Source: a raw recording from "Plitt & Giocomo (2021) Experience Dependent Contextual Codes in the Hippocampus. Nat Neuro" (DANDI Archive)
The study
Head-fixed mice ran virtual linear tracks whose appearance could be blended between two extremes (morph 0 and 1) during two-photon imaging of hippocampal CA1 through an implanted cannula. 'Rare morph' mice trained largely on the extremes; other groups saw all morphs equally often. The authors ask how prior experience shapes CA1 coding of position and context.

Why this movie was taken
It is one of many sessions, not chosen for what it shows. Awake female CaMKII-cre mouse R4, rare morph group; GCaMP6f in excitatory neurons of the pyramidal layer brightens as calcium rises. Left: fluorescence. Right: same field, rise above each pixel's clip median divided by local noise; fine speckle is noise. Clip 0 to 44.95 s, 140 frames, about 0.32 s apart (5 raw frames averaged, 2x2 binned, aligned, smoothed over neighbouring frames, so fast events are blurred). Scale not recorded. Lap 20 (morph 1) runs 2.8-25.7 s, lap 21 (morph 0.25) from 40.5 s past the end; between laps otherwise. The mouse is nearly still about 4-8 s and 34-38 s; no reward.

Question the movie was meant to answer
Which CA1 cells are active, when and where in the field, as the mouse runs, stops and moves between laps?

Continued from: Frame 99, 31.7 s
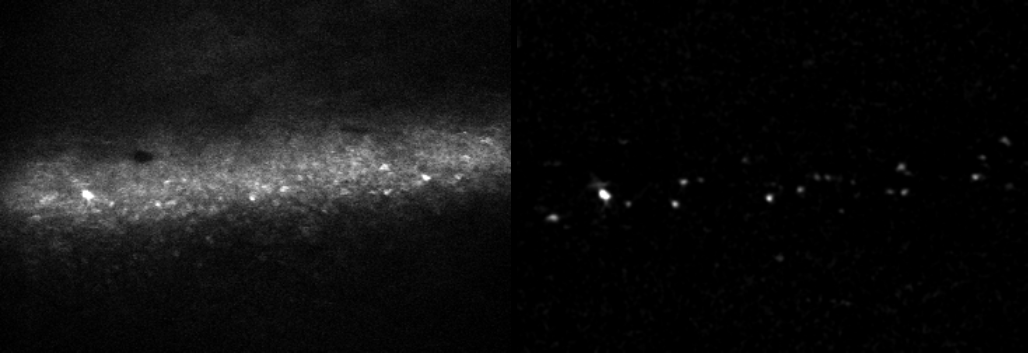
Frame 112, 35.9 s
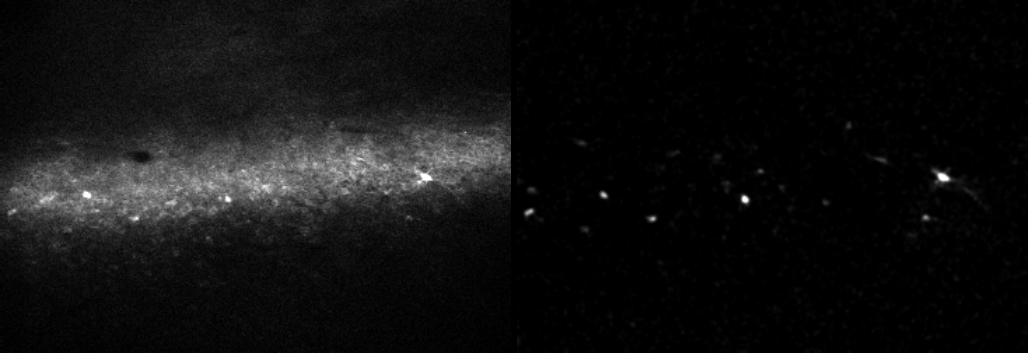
CA1 loses part of its active group as the mouse comes to a stop at about 34 s, but other pyramidal cells fire strongly while it is nearly still. A pair near the far end and a cell that peaks at 33.0-33.6 s are nearly gone by 34.6-35.2 s, as expected if movement-related drive drops and calcium is cleared. The branch-bearing cell near the vessel-side end loses its processes by 32.3 s and dims slowly, still active at 35.9 s.

Activity also rises near the stop and during rest. A mid-layer cell is strong by 34.3-34.6 s and fades as another lights up by 35.9 s. Toward the far end, a soma with high baseline fluorescence rises by 35.2 s and is intense by 35.9 s, lighting branches and a long curved process, probably a burst invading its dendrites. Both the mid-layer cell and this soma also fired as lap 20 began, and the soma again during running after that lap, so it is not a rest-only cell. Resting CA1 cells often burst during sharp-wave ripples, but this imaging cannot detect those.

An isolated process is bright at 34.6 s and weakens over 1.3 s, perhaps a dendrite of an out-of-plane cell, though stopping could shift focus.

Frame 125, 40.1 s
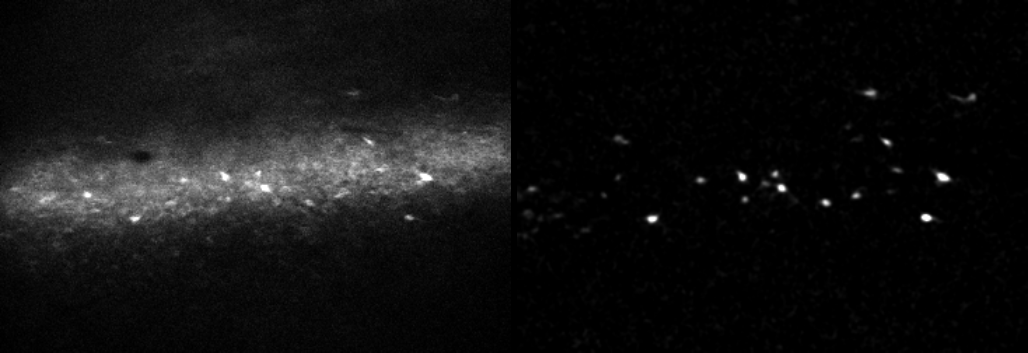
CA1 keeps a small group of pyramidal cells active through the stop, then widens recruitment as the mouse starts moving again at about 38 s, before lap 21 begins at 40.5 s. During rest, the intense far-end soma loses most of its branches by 36.5-37.2 s but stays bright, while a cell below it is strong by 36.2-36.5 s. As movement resumes, the soma's branches light again at 38.2-38.8 s and the lower cell strengthens further. Both remain strong at 40.1 s, so they probably keep firing and are not confined to rest. In mid-layer, one cell holds until 39.5 s, and a neighbour peaks near 37 s and fades.

A cell beside that mid-layer soma goes from undetected at 37.2 s to strong by 38.5 s. Toward the vessel-side end, the cell that was active before lap 20 fires again at 38.5-39.8 s. Others follow, including a cluster with a fine process and a lower-edge cell by 40.1 s; the brightest of the cluster is the mid-layer cell of 34.6 s. Renewed movement could supply this drive, but position or elapsed time could too; the lap 21 scene cannot have started it.

Elongated structures above the layer brighten by 39.5 s, perhaps dendrites of bursting cells or displaced somata, though movement could shift focus.

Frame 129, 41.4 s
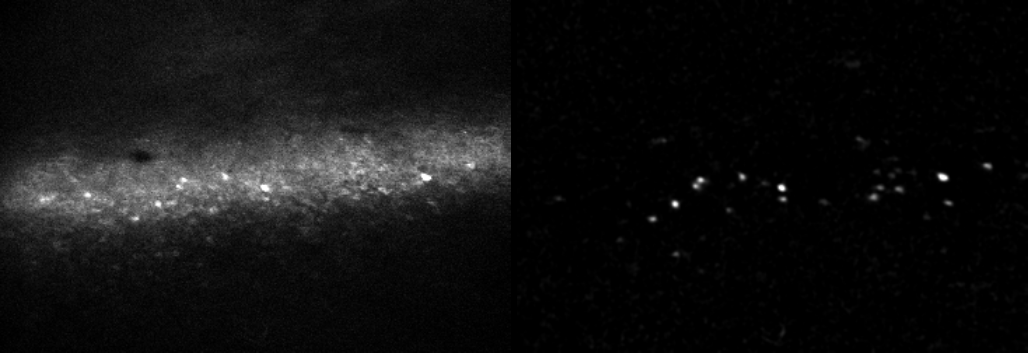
CA1 turns over part of its active group as lap 21 begins at 40.5 s, but some of the loss starts earlier. The cell below the intense far-end soma and one between it and mid-layer already dim by 40.4 s and are nearly gone by 41.4 s, as expected if spiking stopped and calcium was cleared. The mid-layer cell that persisted through the stop is also gone by about 40.8 s. The far-end soma and the mid-layer cell with a fine process, recruited by 40.1 s, stay bright across the lap start, probably through continued firing. The latter's processes are lost by about 41.1 s, suggesting weaker bursting.

Toward the vessel-side end, one of a pair is on by 40.1 s and strengthens with its neighbour. It and the mid-layer cell also fired around the start of lap 20. Both laps thus recruit some of the same cells despite different scenes, though most active cells differ. Other recruits are detectable only after the lap begins: a cell against the mid-layer soma and a small group past the middle build through 41.4 s, and another toward the vessel-side end goes from faint at 41.1 s to strong. This fits cells near the track's start, but movement and chance remain possible.

The structures above the layer fade together by about 41.1 s, so a focal shift may contribute alongside dendritic clearance.

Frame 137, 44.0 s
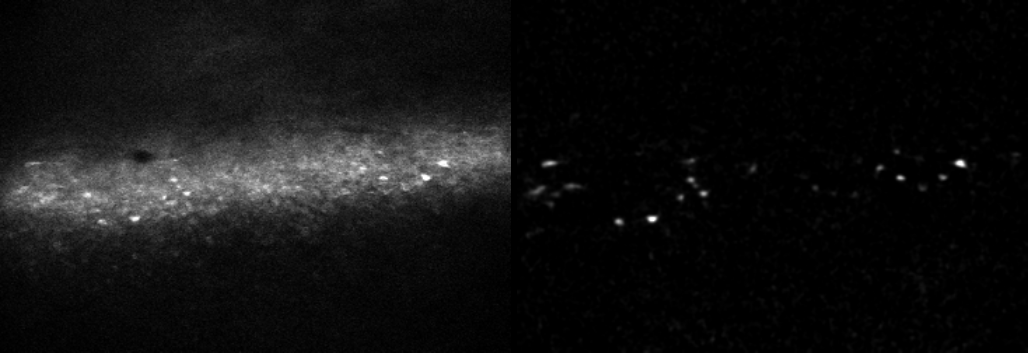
CA1 hands lap 21 from its first recruits to a new group within about three seconds. The strong cell toward the vessel-side end collapses between 41.7 and 42.4 s, the pair beside it and the mid-layer cell fade more gradually to near baseline by about 43 s, and the cells past the middle peak around 41.7-42.4 s and decline, as expected when spiking stops and calcium is cleared.

Replacements are staggered. Near the faded pair, one cell peaks at 43.0 s, while another farther toward the vessel-side end rises by 42.7 s and persists. Beside that one, a cell already active at 41.4 s nearly disappears by 43.0 s, then fires strongly by 44.0 s, so it had two bouts rather than one smooth episode. At the far end, the intense soma finally weakens, slowly from about 42.7 s, as a neighbour brightens from 43.7 s.

This fits successive place fields, as the mouse covers some 85 cm between 42 and 44 s, but running speed could contribute, and one morph 0.25 pass cannot reveal context coding. Several elongated structures at the vessel-side end brighten together by 43.7 s, perhaps active dendrites, though a focal shift could reveal them.

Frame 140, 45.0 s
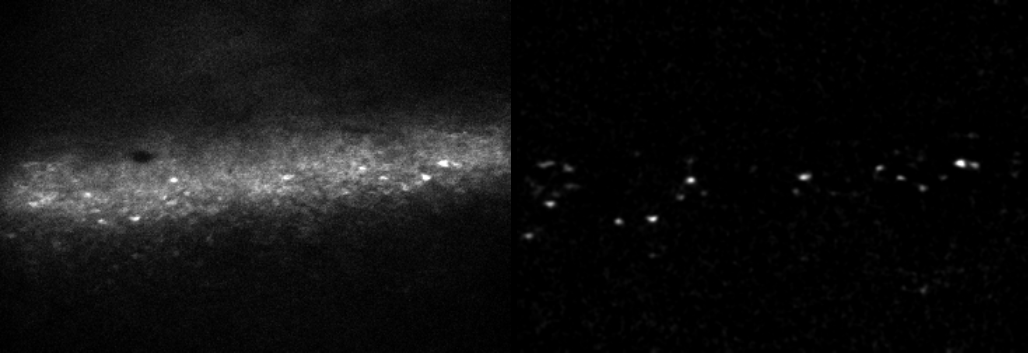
CA1 keeps handing over activity about 4 s into lap 21, with several pyramidal cells joining before their predecessors have cleared their calcium. Past the middle, a cell not detected at 44.0 s is strong by 44.6 s. Beside the far-end cell that stays bright, an adjoining cell switches on over the same period. The long-active far-end soma loses nearly all its displayed rise, yet its raw fluorescence is still well above its own level at 13-25 s. That rise is measured against the clip median, which is high for a cell active this long, so its calcium has probably not yet returned to rest.

Toward the vessel-side end, a lower soma goes from faint to strong by 44.6 s, and another outside the dense layer rises more weakly. Near the vessel, one cell strengthens as its neighbour fades, while a persistent pair wanes only slightly, probably with continued firing.

Most of the elongated structures dim gradually, but one brightens, so a uniform focal shift explains this less well than staggered dendritic activity. Overlapping place fields fit the relay; speed remains an alternative, and the clip ends before the newcomers' durations are known.

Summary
CA1 pyramidal cells keep calcium low until they fire. Spikes, especially bursts, admit calcium that brightens GCaMP6f and then clears over hundreds of milliseconds or longer. In this movie, a small, changing subset of the layer was active at any time.

Several cells came on before lap 20 (0-2.8 s), and new ones followed at its start. Most activity subsided as the mouse stopped (about 4-8 s), although three cells brightened almost together at 5.2-5.8 s, and activity rebuilt with movement. From 10 to 25.7 s, cells along the layer came on in staggered, overlapping episodes, as expected of place fields entered in turn, but several fired in two or more bouts. Turnover continued after the lap, without a layer-wide reset, and recruitment was broadest at 28-30 s, between laps. Three cells that fired as lap 20 began returned just after it ended. During the second stop (34-38 s) some cells faded, but others fired strongly, including a far-end soma with lit branches. Recruitment widened before lap 21 and turned over again from 40.5 s.

Some bursting cells lit nearby processes that dimmed before their somata, probably because thin dendrites clear calcium faster.

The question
The movie answers this partly. It shows clearly which cells are active, where and when: scattered cells along the whole layer plus a few outside it, with a changed active set at 14.2, 23.3, 31.7 and 45.0 s. Behaviour is linked more loosely. More cells are recruited when the mouse runs faster (rank correlation about 0.66 over 2 s bins), and many fade by 7.1 s and 34.6-35.2 s, around the stops, while others fire through rest. Fixed structure shifts slightly at speed, so focus may contribute. Speed alone does not set which cells fire: turnover continues at nearly steady running (18-22 and 24-32 s), and needs no lap. Position and elapsed time remain confounded, fast events are blurred, and one pass at each morph cannot establish place fields or context coding.

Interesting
1. Some somata stay bright after their branches dim (27.2-28.1, 30.4-31.7 and 35.9-37.2 s). This could mean bursts invade dendrites and then give way to weaker firing. The dissociation is fairly clear, but its cause is uncertain, since weak branches may sink into noise or leave focus. Fast imaging at several depths with sparse labelling could test it.

2. Some cells keep a link to lap transitions or stops rather than one place. The far-end soma fires as lap 20 begins, again while running after it (26.5-29 s), and from about 35 s into lap 21, so it does not simply prefer rest. Three other cells fire around the start of both laps in the same order, though the scenes differ. They may code the approach to the track's start, but the whole population is not clearly more alike then, so chance is possible. Many laps and stops, with field-potential recording to catch ripples, would test this.

3. Two cells outside the dense layer fire together at 10.4-11, 14.6-15.2, 16.5-17 and 21-22 s (correlation 0.85), with a third joining twice. This suggests shared input to displaced pyramidal cells, or matching repeated fields. The co-firing is clear but its cause is not: the first fires without the second near 29 s, and some bouts coincide with slight focal shifts. Correlations across many laps, with motion tracking and anatomical identification, would test it.

